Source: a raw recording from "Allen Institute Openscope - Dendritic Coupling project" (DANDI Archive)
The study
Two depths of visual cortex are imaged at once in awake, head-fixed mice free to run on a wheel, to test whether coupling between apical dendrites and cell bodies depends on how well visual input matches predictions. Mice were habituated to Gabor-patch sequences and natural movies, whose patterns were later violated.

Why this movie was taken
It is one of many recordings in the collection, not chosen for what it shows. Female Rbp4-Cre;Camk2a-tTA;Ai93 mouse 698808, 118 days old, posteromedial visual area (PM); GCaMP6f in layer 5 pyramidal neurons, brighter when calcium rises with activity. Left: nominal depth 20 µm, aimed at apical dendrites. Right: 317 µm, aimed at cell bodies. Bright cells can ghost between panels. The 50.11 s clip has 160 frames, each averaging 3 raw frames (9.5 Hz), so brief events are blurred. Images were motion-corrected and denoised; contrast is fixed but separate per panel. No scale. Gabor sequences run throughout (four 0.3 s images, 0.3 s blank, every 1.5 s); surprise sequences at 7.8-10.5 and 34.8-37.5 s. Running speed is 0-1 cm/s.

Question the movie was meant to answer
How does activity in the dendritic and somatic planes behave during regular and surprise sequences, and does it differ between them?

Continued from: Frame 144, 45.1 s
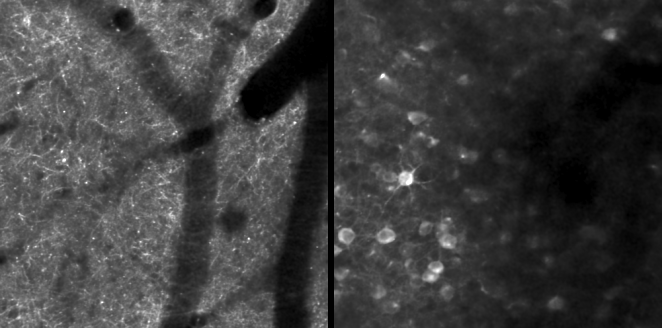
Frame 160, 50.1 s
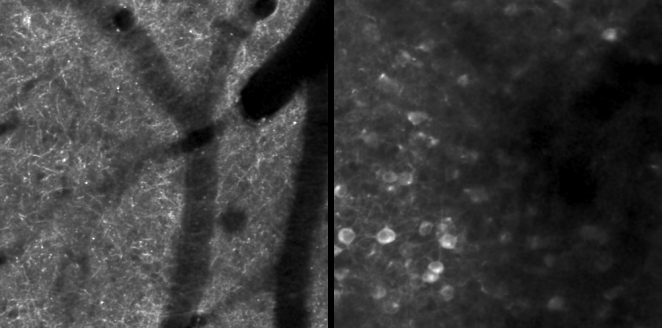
Layer 5 activity ends as it ran for most of the recording, with single neurons taking brief turns during regular sequences. The row neuron falls by 45.7 s, then fires again at 46.3 s, one cycle after its last burst and again 1.0 s into a sequence; one of the corner branches brightens weakly with it. The soma below the touching pair rises at the same moment.

At 46.6 s, a field-edge soma, a dim-side profile and layer 1 branches beside an upper vessel are bright together; all have faded by 47.6 s. They are candidate partners without a visible link. A small cell beside the touching pair rises at 47.6 s and is back near rest by 48.5 s. One of the large ringed pair saturates at 49.2 s with lower tuft segments also lit. At 49.5 s several of the upper layer 1 branches from the 32.5 s event light again, with the same compact deep profile, which makes that profile their likely trunk. By 50.1 s these have nearly recovered.

Overall, tuft events are brief and spread over several branches, while somatic bursts are discrete and fade more slowly. Several deep profiles and somata repeatedly light with the same branches, and several cells keep a fixed time within the sequence. Neither plane shows a clear population-wide surprise response, but two surprise periods cannot settle whether surprise changes activity or coupling.

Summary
Layer 5 pyramidal neurons receive input on basal dendrites and on tufts in layer 1. Spikes back-propagating up the apical dendrite, and dendritic calcium spikes, can couple the tuft to the cell body. Here the mouse sat nearly still, and somatic firing was sparse and passed from cell to cell. Strong events, probably bursts, saturated single somata and outlined proximal dendrites (6.3, 20.2, 44.8 s). Some overlapped: at least six cells near 4.1 s, several at 17.6 s, two at 25.5 and 38.4 s. Most neighbours stayed at rest, and somata usually lost most of their signal within about a second.

Layer 1 activity ranged from single compact dendrites (10.4, 17.0 s) to several separated branches lighting together (13.2, 20.2, 24.9, 26.8, 32.5 s). Branches usually faded within about 0.6 s, as expected from faster calcium clearance in thin processes. By 50.1 s both planes were near their starting state.

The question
The movie answers this partly. The planes differ: tuft calcium came as brief local or multi-branch events, whereas somata gave discrete, longer-lasting transients. They are also linked: several deep somata and profiles lit repeatedly with the same layer 1 processes, at positions unlike ghosts. Other bursts lacked a visible tuft event (25.5, 28.0 s), but those tufts may lie outside the field.

Neither surprise period produced a population response. The deep plane was rather quiet in both, but some regular stretches were as quiet. The events at 34.7–36.9 s repeated pairings that began before surprise. The broadest tuft events and strongest bursts came during regular sequences, which filled most of the clip. Two surprise periods cannot reveal a modest effect on activity or coupling.

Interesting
1. Several neurons kept a fixed time within the 1.5 s sequence. A row cell peaked 0.8–1.0 s in on nine occasions, a soma high in the field 0.7–0.9 s in on eight, and a dim ringed cell 0.6–0.7 s in on four. No such alignment appeared in a natural-movie recording from the same mouse and area. Each probably follows one image. In a related design, patch orientation changed between sequences (PMC10192216); if so here, orientation preference could explain the skipped cycles. Confidence is high for locking, low for its cause; align the full session to image identity and orientation.

2. The soma below the touching pair lit with the same small layer 1 spot in each strong event (4.1, 17.3, 20.2, 26.2, 29.3, 34.4, 38.4 s), and the spot never lit without it. A compact deep spot and short tuft segments (6.6, 20.2, 25.2, 35.9, 39.7 s), and an elongated profile and corner branches (34.7, 36.9 s), also recurred together. Confidence is moderate to high for the first two pairings, lower for the third; trace the trunks in a z-stack.

3. Pairing was not always complete. A soma farther up the field lit a tuft segment at 17.3 and 30.6 s but barely at 43.2 s. In primary visual cortex, tuft transients occur at about 60% of the somatic rate (PMC6974354). Confidence is low with three strong events; compare many bursts graded by size.

